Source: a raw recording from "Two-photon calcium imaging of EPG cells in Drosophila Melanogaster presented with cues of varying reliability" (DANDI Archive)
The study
The authors image EPG neurons, the head-direction (compass) cells of the Drosophila central complex, in head-fixed flies walking on an air-supported ball. They ask how the reliability of cues shapes the head-direction signal, and how cues are combined and learned.

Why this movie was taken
It is one of many recordings with visual and/or wind cues, and was not chosen for what it shows. An adult female (fly 64, 60D05/GCaMP7f) sees a bright stripe rotating in open loop, independent of her turns; stripe speed, direction and position are not in the file. The protocerebral bridge, a row of glomeruli in which each half maps the full circle of directions, runs across the frame. GCaMP7f brightens with calcium, a proxy for activity. Top: two-photon fluorescence, mean of 12 planes. Bottom: rise above each pixel's 20th percentile in this clip, smoothed; leftover brain movement also shows there. Clip 0 to 29.88 s, 138 frames, about 0.22 s apart, each averaging two volumes; motion-corrected in plane, fixed contrast. Ball heading is listed to 27 s: turning in the first 3 s, almost constant from about 3 to 14 s, then turning again. No spatial scale; the view is rotated and may be mirrored, and depth is lost.

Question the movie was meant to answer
How is EPG activity distributed along the bridge, and does it change over time while the stripe rotates independently of the fly?

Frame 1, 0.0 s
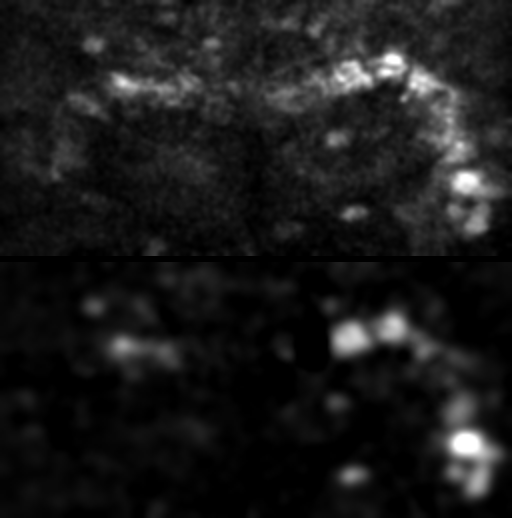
EPG neurons carry the fly's sense of heading. Their dendrites tile the ellipsoid body, a ring outside this view, and their axons end in the glomeruli of the bridge. In other work, recurrent excitation and broad inhibition, partly through Delta7 neurons, confine activity to one bump on the ring, which appears in the bridge as two matched bumps, one per half. PEN neurons shift the bump when the fly turns, while inhibitory ring neurons anchor it to visual cues through plastic synapses. A stripe rotating independently of her turns sets these inputs in conflict, so the bump could follow the stripe, her own turning, or a compromise.

At the start, while the ball record shows her turning, EPG activity is already localized. In the brighter half, two neighbouring glomeruli between the midline and the bend are well above baseline, with a weaker one beside them; in the other half, a fainter active patch lies partway along the arm. This fits paired bumps, though unequal labelling or depth could explain the imbalance. The very bright spot at the outer end of the brighter half may be an outer glomerulus or a cell body; isolated spots off the bridge are probably somata. One frame cannot show which input is steering the bump.

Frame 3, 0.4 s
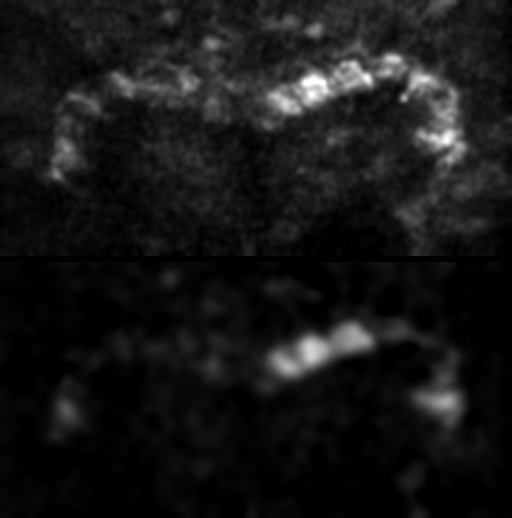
The EPG bump is moving around the compass, and its two copies shift the same way along the bridge. In the brighter half, activity peaks in the two glomeruli near the bend, then moves inward: two glomeruli closer to the midline light up while the one at the bend dims. In the fainter half, the mid-arm patch fades as the outer end brightens. The brighter half's outer end also rises, as expected if activity leaving one end of a full-circle map re-enters at the other.

Most of the move comes in the last 0.2 s and spans one to two glomeruli, very roughly 45 to 90° of heading. The ball turns 86° over the first second, so PEN input could contribute to a shift of this size, but stripe motion could equally produce it, and nothing here separates them. GCaMP decay probably leaves a trail that broadens the bump.

The very bright spot I called a possible outer glomerulus vanished along with off-bridge spots within one frame, so it was more likely a soma moving out of the imaged depth.

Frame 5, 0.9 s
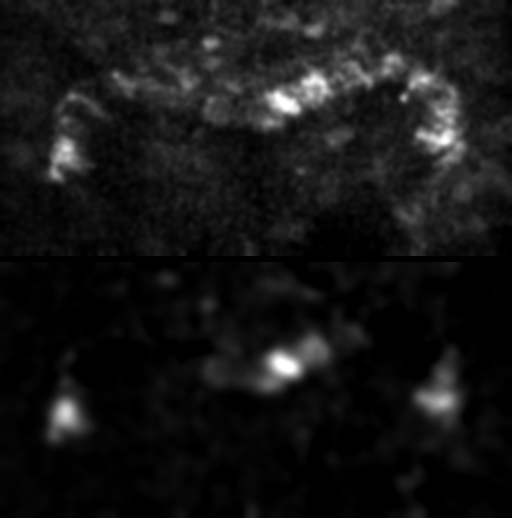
The EPG bump keeps travelling the same way round the compass, and its trailing edge shuts down as its leading edge builds. In the brighter half, the glomerulus nearest the bend fades first, by 0.7 s, then the middle one dims by 0.9 s. Their inner neighbour rises to become the single peak, and a weaker signal appears still closer to the midline. The fainter half's outer end brightens steadily in step, as expected in known bridge wiring, where inner glomeruli of one side share a heading with outer ones of the other.

The peak moves about one glomerulus in 0.44 s, roughly 100° per second. The narrowing fits the trail of residual calcium clearing, probably with inhibition silencing the neurons left behind. She is still turning, so PEN drive remains plausible, but stripe motion cannot be excluded.

The brighter half's outer end only dips and recovers, so my suggestion of re-entry there is not yet strengthened.

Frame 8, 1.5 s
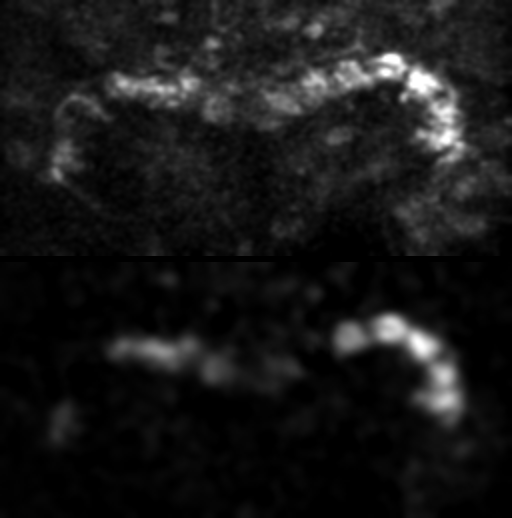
The EPG bump has wrapped around the compass map in both halves of the bridge. In the brighter half, the outer end lights up strongly by 1.1 s while the inner glomeruli are still active; those then fade as activity climbs from the outer end to the bend and, by 1.5 s, to the glomerulus just inside it. In the fainter half, the outer end dims as activity appears near the midline and spreads to mid-arm. The same direction of travel in both halves is what two full-circle maps predict, so the re-entry I could not confirm at 0.9 s is now well supported.

The shift is fastest after 1.1 s, several glomeruli in about 0.4 s, probably a few hundred degrees per second, and the bump is nearly back where it began. Five active glomeruli in the brighter half probably combine fast movement, frame averaging and lingering calcium. The ball record turns back between 1 and 2 s, from 86° to 48°, while the bump keeps its direction and speeds up. PEN input from her turning is therefore an unlikely main drive, which leaves the stripe as the better candidate, though its position is not recorded.

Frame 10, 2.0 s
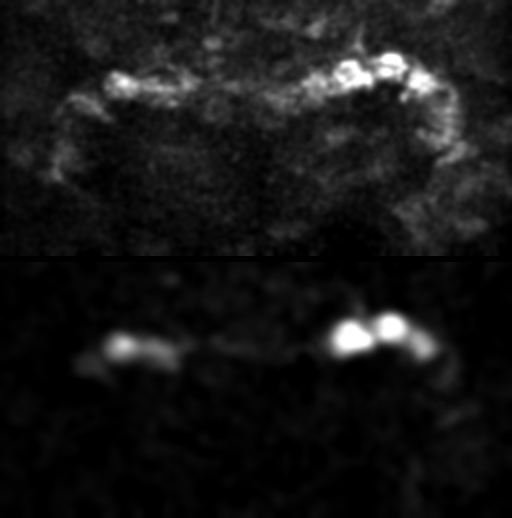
The EPG bump has slowed and sharpened, having completed about one lap of the compass in 2 s (roughly 180° per second on average). In the brighter half, the two outermost active glomeruli lose most of their signal by 1.7 s, while the one just inward of the bend rises to match its neighbour. By 2.0 s these two dominate and a third is fading behind them. The fainter half matches this: its near-midline activity dies away, its peak settles farther outward along the arm, and a faint signal appears beyond it.

The quick loss of the outer signal supports my reading that the five-glomerulus width was a trail of calcium and motion blur, not a lastingly broad bump. Calcium probably builds up as the bump lingers over the same neurons, with inhibition silencing those left behind. By 2 s the ball has turned only 48° net, after reversing, while the bump has gone once round. Self-turning cannot account for that through PEN input alone, so the stripe probably sets the pace, and the brief slowing may reflect its hold on these headings.

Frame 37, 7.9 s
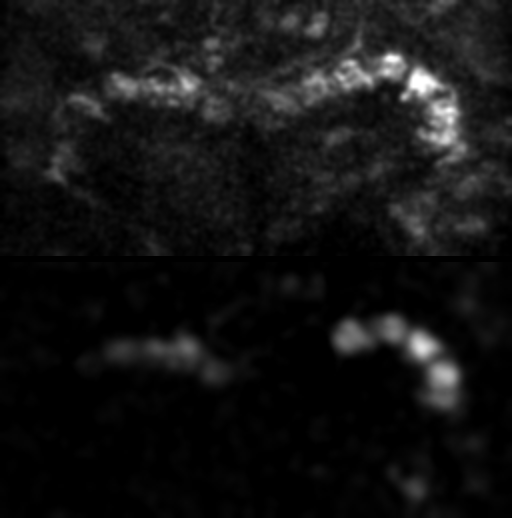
The EPG bump is still circling although the ball record shows almost no turning since about 3 s, so the stripe is probably driving it, through ring-neuron input to the ellipsoid body. It has not paused since 2.0 s: the inner glomeruli of the brighter half switch on again near 2.0, 4.0 and 6.0 s, a pace of about 180° per second that matches the first lap. In the latest lap, activity peaks near the midline at 6.3 s, builds in the outer arm by 7.0 s, then climbs back to the bend and the glomerulus inside it by 7.6 s, with the fainter half in step.

Within each lap the bump is now less compact. Since about 3 s the brighter half's outer arm has no longer fallen silent between visits, and at 6.1 s it is still active while the inner glomeruli light up. Some calcium therefore stays at one group of headings instead of only trailing the moving bump, perhaps because visual synapses favour them or because inhibition clears them less fully.

The bend and inner glomeruli peak lower than at 2.0 s, and four or five glomeruli share the activity at 7.9 s. In other studies the EPG bump grows with turning speed (PMC9729112, PMC5440168), so her stopping could explain the weakening.

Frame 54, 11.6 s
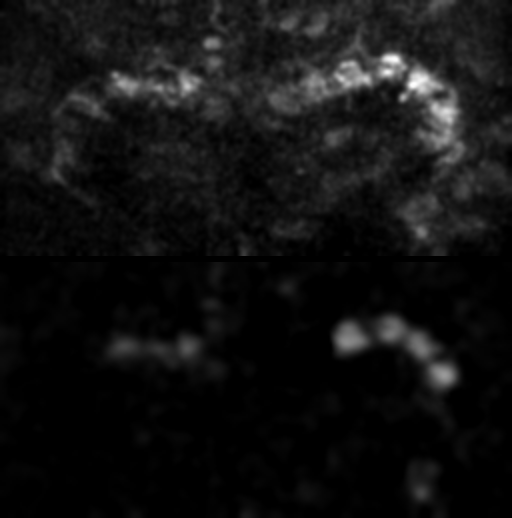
The EPG bump keeps circling in the same direction while the ball record shows her almost still. From about 9.6 to 11.6 s it completes one lap and returns to nearly the same glomeruli. So regular a lap without turning strengthens the case for the stripe, though its position is unknown.

The lap is uneven. Four glomeruli around the bend are active at 9.6 and 9.8 s, then activity shifts within about 0.2 s toward the midline, narrowing to one main glomerulus by 10.5 s as the fainter half's outer end lights up. By 10.9 s it re-enters the brighter half's outer arm and lingers there. By 11.6 s the glomerulus inward of the bend has risen to match it, without the bend ever peaking.

The outer arm stays strongly active for more than half of each lap here, while each inner glomerulus is on for only about half a second. Calcium has also kept falling in the inner and bend glomeruli but hardly at all in the outer arm. The weakening is therefore uneven across headings and not just a lower overall gain. The neurons of the outer-arm headings may be favoured by learned visual synapses, or the stripe may be seen better there.

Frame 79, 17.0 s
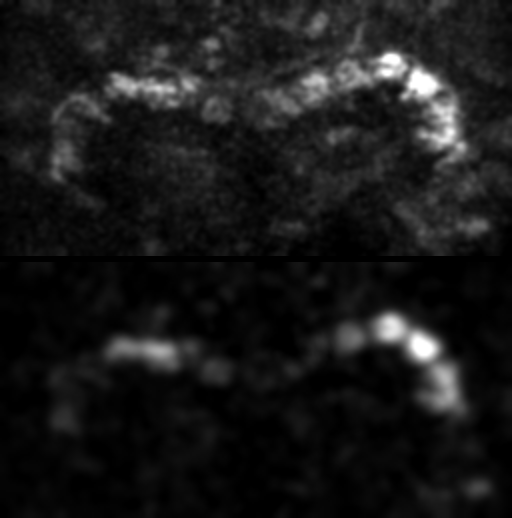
The EPG bump still makes one lap about every 2 s in the same direction, but it is now stronger. Two more weak laps pass by 15.0 s, when the bend glomeruli brighten abruptly and exceed every bend peak of the preceding still period by 15.3 s. The inner pair follows near 15.9 s. The ball record shows slight turning again from about 14 s, so higher calcium fits my earlier link between immobility and weak activity, although the ball moves only about 10° by 16 s. The lap time has hardly changed between turning and stillness, which favours the stripe as pacemaker; PEN input may still add to it.

The latest lap is uneven. Activity lingers around the bend until 15.7 s, shifts inward by 16.1 s, and holds in two inner glomeruli until 16.6 s while the fainter half's outer end is strongly active. Re-entering at the outer end, it reaches the bend by 17.0 s. Between visits the outer arm now falls silent for the first time since about 3 s, so the bump is compact again. Stronger drive with inhibition probably clears the neurons left behind.

The bend pause recurs, but the long outer-arm stay of the 9.6 to 11.6 s lap does not, so not all pauses mark fixed favoured headings.

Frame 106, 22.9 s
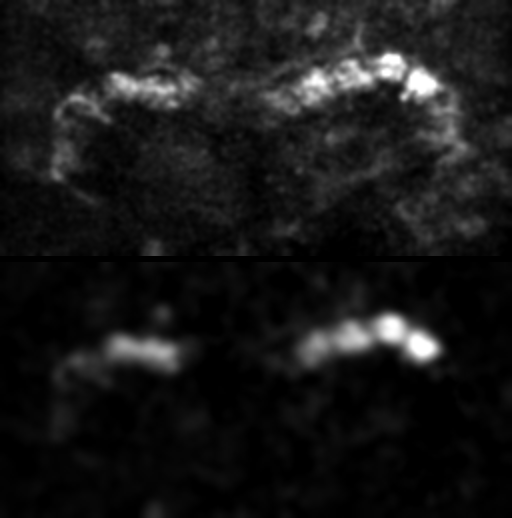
The EPG bump keeps its 2 s rhythm, but its passage through the brighter half's outer arm is fading out. That arm is strongly active at 18.8 s, only weakly at 20.5 s and almost silent at 22.7 s. In the latest cycle three glomeruli at and inside the bend dominate at 21.2 s, and by 22.2 s activity is confined to two near the midline while the fainter half's outer end lights up. Then the inner peak fades as the bend recovers, so that by 22.9 s the bend dominates, and the fainter half returns to mid-arm with almost no near-midline activity.

The glomeruli in between stay moderately active, but the bend's outer side overtakes them. A bump sliding backward would reach them first, so this looks more like one heading replacing another. In other work, moving a cue suddenly can reset the bump (PMC5440168), probably through competition via shared inhibition. The stripe reappearing after a stretch out of view or poorly seen could do this. PEN drive from her turning explains it less well, because the 2 s rhythm does not shift. A 2 s return therefore need not mean that every heading is visited equally. Bend activity is as strong as at 17.0 s.

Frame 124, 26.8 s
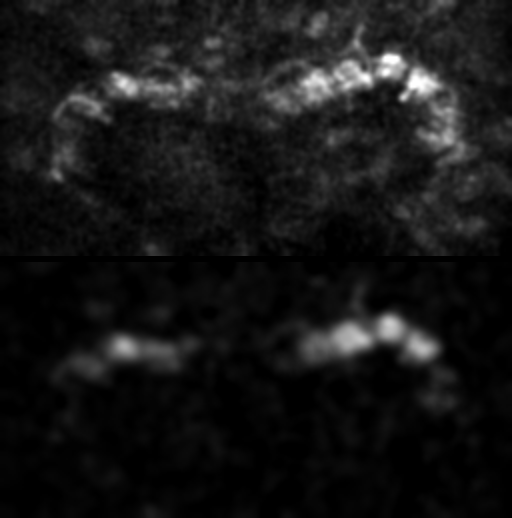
The EPG compass is again switching headings rather than completing a clear lap, as it also did near 24.6 s, so the pattern from 22.9 s now repeats on the same 2 s beat. From 24.9 to 25.7 s the bump moves in its usual direction: calcium concentrates in two glomeruli at and just inside the bend, then shifts within about 0.4 s to two near the midline. The fainter half's activity moves to its outer end, which peaks near 26.0 s. By 26.4 s the bend glomeruli are active again while the inner ones persist, and the fainter half shows separate patches at its outer end and mid-arm. The old heading fades by 26.8 s.

Two headings sharing the ring, each limited by common inhibition, would explain why activity is broad but weak during the handover, though lingering calcium contributes. The brighter half's outer arm brightens only faintly, so a fast, weak passage through it remains possible.

The outer side of the bend is clearly weaker than at 22.9 s, whereas the inner glomeruli still reach the same height. The loss is therefore confined to part of the compass and spreads inward from the outer arm, so a general drop in movement-related gain would not explain it. Weaker visual drive at those headings might.

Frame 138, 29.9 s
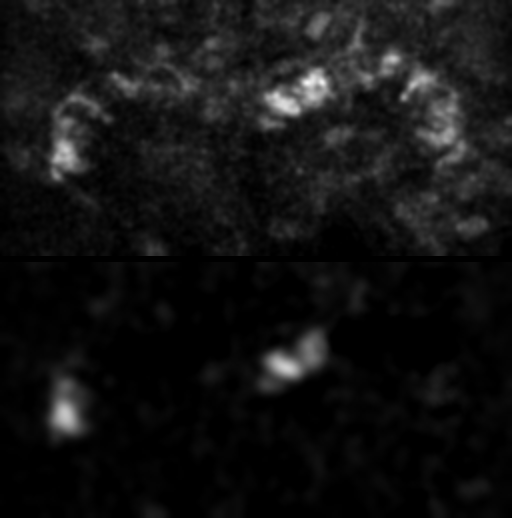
The EPG compass completes a lap through the whole bridge again, in the usual direction and in about 2 s. In the brighter half, two near-midline glomeruli hold the bump from 27.9 to 28.4 s while the outer end begins to rise. By 28.6 s the outer arm dominates, and activity then passes the bend to return to the inner pair by 29.4 s. The fainter half follows, ending at its outer end. The handovers at 22.9 and 26.8 s were therefore not a lasting change, and a weak, fast outer-arm passage may have been missed then.

The bump is also weaker. In this last lap the bend and inner glomeruli rise clearly less than in the lap before, while the outer arm regains activity, a balance like that of the still period. At 28.8 s calcium is weak and spread along most of both halves, then condenses around the bend by 29.0 s. Lingering calcium probably contributes, but the drive holding a single bump may also have weakened, perhaps with the stripe poorly visible. Recurrent excitation and inhibition probably then rebuild a sharp bump.

The inner stay at 27.5 to 28.4 s again hints at a favoured heading. The ball record ends at 27 s, so neither turning nor stopping can be tested.

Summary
EPG neurons hold the fly's heading as one bump of activity, which recurrent excitation and broad inhibition are known to maintain. PEN neurons and visual ring neurons can both move it. Here the bump appears as paired patches that travel the same way in both bridge halves. It completes a lap between 0 and 2.0 s, then keeps circling while the fly barely turns (about 3 to 14 s).

One inner glomerulus of the brighter half switches on every 1.94 s on average (range 1.8 to 2.1 s) from start to end, roughly 185° per second. This beat holds through turning and stillness, and the first lap keeps it although the ball turns 86° and then back, so the stripe is probably the pacemaker throughout. Bend and inner glomeruli weaken from about 2 to 14.5 s and recover from about 15.0 s, while the outer arm stays active in stillness. From 20.5 to 26.6 s the outer arm is crossed only weakly or not at all, and the bump seems to swap headings; a clear lap returns by 29.4 s, weaker than before.

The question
EPG activity forms a localized bump in each half, usually two to five glomeruli wide, and it changes continually. The 0.0, 1.5, 7.9, 22.9 and 29.9 s frames show different positions. At 29.9 s, for example, the brighter half's inner pair is active with the fainter half's outer end, the offset expected from two full-circle maps.

The movie answers distribution and change clearly. It answers the cause only partly: laps during near-stillness and a steady period argue strongly for the stripe, and other open-loop recordings agree. Two other flies with different turning show nearly the same 1.9 s period, and this fly's other recording laps about every 3.9 s, twice as long, as a stripe at half speed would give. A fourth fly shows no such beat, so following is not obligatory. Without stripe position neither locking nor lag can be measured. PEN contributions, and whether the laps near 22.9, 24.6 and 26.8 s were complete, remain unresolved. The halves' unequal brightness may reflect labelling or depth.

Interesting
1. Bump strength changes without bump speed, and not equally at all headings. After she stops, the glomerulus just inside the bend loses over half its calcium rise while the outer arm changes little; matching headings in the fainter half behave similarly, so a depth shift is an unlikely cause. Recovery begins about 1 s after slight turning resumes. EPG bumps grow with turning speed in other work (PMC9729112, PMC5440168), but behavioural state would have to act with heading-specific visual drive here. The dissociation is fairly certain; its cause is not. Test: match calcium to total movement over many bouts, and silence PEN or neuromodulatory neurons.

2. The inner glomerulus's time above half its peak varies: about 1 s in the first laps, 0.5 s at 8 to 14 s, 1.3 to 1.4 s at 19 to 26 s, and 0.6 s at the end. Scaling to each peak keeps the difference, so stronger calcium alone does not explain it, although bright peaks are partly saturated. Because it reverses, a steadily accumulating plastic change is a poor fit; state or changing visual drive fits better. The same inner headings are held long in this fly's slower recording, hinting at a lasting bias in its visual map. Confidence is moderate to low. Test: compare normalized dwell with stripe position before and after prolonged rotation, with ring-neuron plasticity blocked.

3. At handovers, two headings appear active together (26.4 s), and activity spreads weakly along the bridge at 28.8 s. The far side of the bend overtakes the glomeruli between, so backward sliding is unlikely; the bump may jump or briefly dissolve when the stripe is poorly seen. Confidence is low because calcium lingers and a faint outer-arm signal remains. Test: image the ellipsoid body faster, with voltage indicators and logged stripe position.

